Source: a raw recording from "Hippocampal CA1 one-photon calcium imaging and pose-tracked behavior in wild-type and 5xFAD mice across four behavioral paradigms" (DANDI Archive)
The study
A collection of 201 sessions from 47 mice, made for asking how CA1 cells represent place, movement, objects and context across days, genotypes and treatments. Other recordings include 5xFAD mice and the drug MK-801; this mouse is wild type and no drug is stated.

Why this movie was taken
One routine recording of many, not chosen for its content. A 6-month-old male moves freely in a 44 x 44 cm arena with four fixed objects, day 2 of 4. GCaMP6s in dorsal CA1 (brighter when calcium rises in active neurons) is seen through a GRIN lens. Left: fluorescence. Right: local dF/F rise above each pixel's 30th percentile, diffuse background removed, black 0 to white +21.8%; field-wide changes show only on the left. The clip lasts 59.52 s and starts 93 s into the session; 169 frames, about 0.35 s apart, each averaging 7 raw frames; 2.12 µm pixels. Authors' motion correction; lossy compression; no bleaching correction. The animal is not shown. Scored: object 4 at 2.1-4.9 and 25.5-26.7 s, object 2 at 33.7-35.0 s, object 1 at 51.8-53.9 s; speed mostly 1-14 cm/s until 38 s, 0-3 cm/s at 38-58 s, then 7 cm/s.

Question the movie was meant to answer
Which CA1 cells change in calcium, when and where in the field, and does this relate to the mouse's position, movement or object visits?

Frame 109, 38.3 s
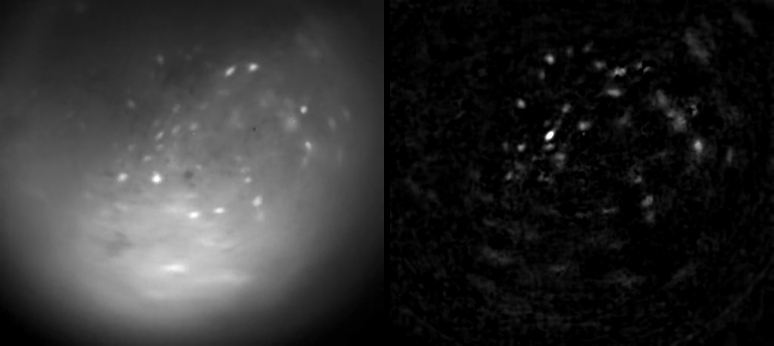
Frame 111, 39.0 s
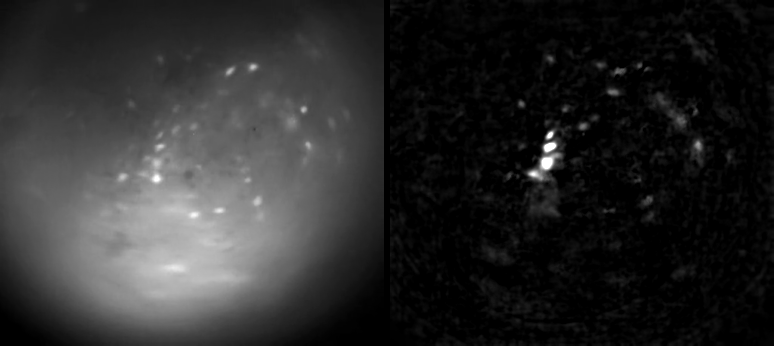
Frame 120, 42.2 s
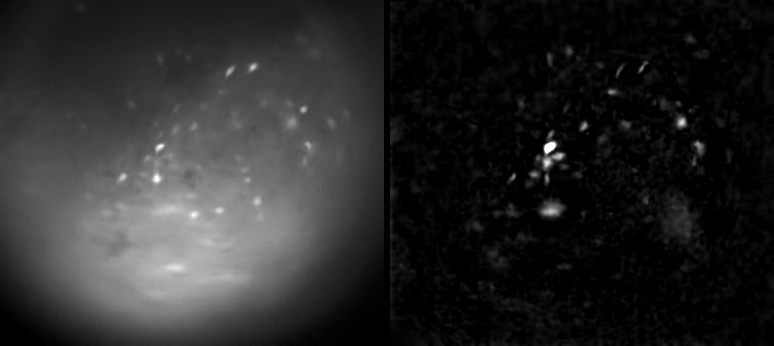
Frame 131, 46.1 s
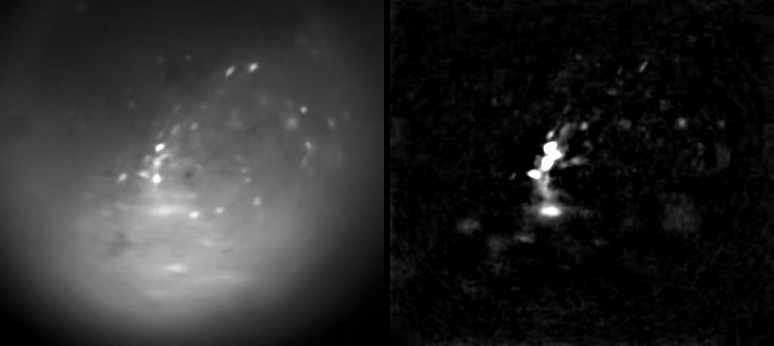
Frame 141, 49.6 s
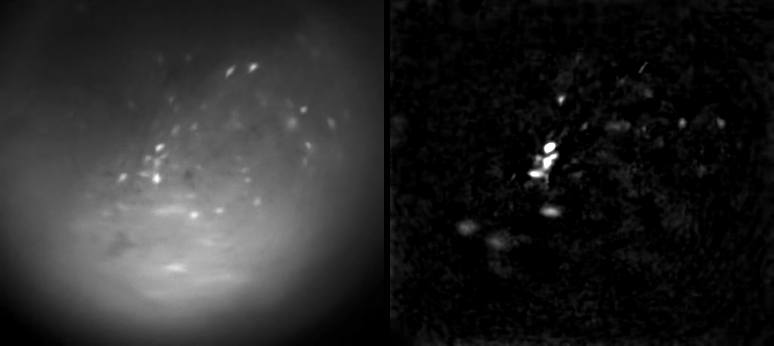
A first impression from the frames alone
The tight cluster is recruited twice from its upper soma downward, ending in a diffuse signal below. Seen: the upper soma is bright first (from 35.8 s), then the somata beneath it rise at 38.6-39.0 s with a diffuse patch below. In the second event the upper soma rises at 45.0-45.4 s, the lower cells reach the top of the scale by 45.7-46.1 s, and a hazy column and the blurred signal below jump at 46.1 s. A patch beside the cluster strengthens slightly earlier, at 44.6 s. Cells elsewhere do not join. Inference: this could be shared input, local coupling or reactivation during rest. Slow local recruitment of neighbours also resembles the confined calcium waves reported in hippocampus after some viral GCaMP expression. That would make it an artefact of expression rather than coding; the expression method is not given here. Scatter between neighbours is a serious further alternative.

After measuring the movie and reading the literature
One hippocampal cell precedes its neighbours, twice
In one mouse, a small knot of neighbouring hippocampal cells that had been dark for about 37 seconds lit up twice, each time about one second after the cell next to them began to brighten, but two events cannot show that this cell caused the others to light up.

What could not be tested comes first: cause. There is no field potential, no raw 20 Hz data and no other session of this mouse, and there are only two events.

The first reader saw a knot of CA1 cells recruited twice from an upper soma downward, ending in a glow below. Both events are real and local. By a uniform count H03 has two multi-source events where shuffles give 0.3 (p = 0.025), and nearly nothing outside joins. Image shifts are at most 0.1 px.

The upper soma U does come first, in 2 of 2 events. In the first it begins a small rise at 37.6 s, larger than in any of 94 earlier windows; in the second it jumps at 44.6 s. M and B follow about 1.06 s later each time. My first draft said the order reversed, because I used half-rise times and U climbs slowly. The first reader's 35.8 s, however, belongs to a different source about 28 µm above U, which fires at other times without the cluster.

Beyond that step no downward sequence is resolved. M, B and the column begin within the same 0.35 s frame, and fits of onset against position are not significant. Some sources do not fit: UT rises between U and M in event 2, and D has its own step at 41.1 s, when focus may have shifted.

The glow is one-sided. In event 2 it is 30.0 grey levels where modelled scatter gives 5.4; in event 1 it is 6.5 against 3.7, so scatter could make over half. Dendrites, neuropil or deeper cells are inferred, not seen.

I favour shared input or local burst activity in a small group, about 50%. The microwave reading rises to about 25%: the viral titre matches, and U to M corresponds to about 32 µm/s, near the published 5-25 µm/s. Against it, the rest lights within one or two frames over up to 100 µm, and the area is smaller. One cell seen in several parts also remains possible, since M and B do not separate.

Replication is not established. By eye H08 and H14 looked similar, but the uniform count gives 0 events in H08 and a chance-level 1 in H14; H26 exceeds chance, probably because bright cells were split.

The cluster acts during one stop, so place and rest cannot be separated, and earlier slow bouts had no event. The nearest paper opened is the microwave study, PMC11265795. What is left as new is a one-second lead by one neighbour, seen twice in one mouse.

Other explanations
1. Aberrant indicator microwave (about 25%, raised from 20%). For: AAV-DJ-CAG-GCaMP6s at about 1e13 vg/mL, 300 nl, matching the titre at which 4/5 mice showed microwaves; confined, plateau-like signal; U leads in 2 of 2, and U to M (about 35 µm in 1.1 s) is about 32 µm/s, near the published 5-25 µm/s. Against: M to column (about 57 µm) lights within a frame in 2 of 2 and M to D (about 100 µm) within two frames in event 2, where such a wave needs 2-20 s; lit tissue about 75 x 150 µm against 200-300 µm; different promoter and serotype.

2. One or two cells seen in several parts (about 12%). For: M and B stay together in a 7-component factorisation. Against: B/M amplitude about 0.5 then 0.7; U, right arm and D have own time courses.

3. Scatter. Whole account about 5%: cannot explain event 2 haze (5.4 of 30.0) or U's lead. For event 1 haze alone it remains serious (3.7 of 6.5). The model uses only in-focus spread, so it may underestimate light from deeper sources.

4. Astrocyte signal, CAG not being neuron-specific (about 5%). Against: rise in one to two frames, column decay 1.4 s.

5. Motion, focus or display artefact of the whole event (under 3%). Against: checks. Focus may contribute at 41.1 s.

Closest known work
Nearest, PMC11265795 (opened in passages): CA1/CA3 microwaves after synapsin-driven AAV indicators, 200-300 µm, 5-25 µm/s, plateau-like, recruiting neighbours. Same: confined prolonged recruitment of neighbours, GCaMP6s, titre. Differs: two-photon, synapsin, travelling front; here one leading cell then near-synchronous neighbours, smaller area, CAG.
PMC12933062 (opened in passages): no local clustering of CA1 place cells with miniature two-photon; says earlier cluster reports may reflect bleed-through. Same issue of neighbours; concerns spatial tuning, not burst-like events.
PMC12517686 (abstract opening only): synchronous CA1 ensembles within about 25 ms by voltage imaging, in immobility and locomotion.
Left as new: only two events in one mouse with a 1 s lead by one neighbour; not a new phenomenon on this evidence.

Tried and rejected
- My own first claim that U lags in event 1: rejected. It used half-rise time, which U's slow climb delays.
- My claim of repeats in 2 of 5 mice: withdrawn.
- Source P (150,160) as a separate early member: dropped; with a tight local ring it does not rise early (z -0.2, 1.2), so its trace was largely spread from neighbours.
- Smooth downward front: not supported.
- Scatter as sole cause of event 2 haze: rejected; for event 1 haze not rejected.
- General excess of neighbour co-onsets in H03: present only with the cluster included; without it 3 and 7 pairs at 12-25 and 25-50 px against shuffle means 1.2 and 3.5, inside the shuffle range.
- Many high-ranked changes in other movies are field-edge effects.

Could processing have made it? Averaging 7 raw frames hides order finer than 0.35 s, so 'same frame' is not simultaneity. Right-panel clipping and median subtraction shape the displayed spread and flatten U; measurements of order and haze use the left panel, where U's centre also clips at its peaks but not at its onsets. Lossy compression could blur weak signals such as U's 7.7-level pre-rise. The 30th-percentile baseline comes from this one-minute excerpt, which also hides whether the cluster fires elsewhere in the session. None of these creates the two large events.

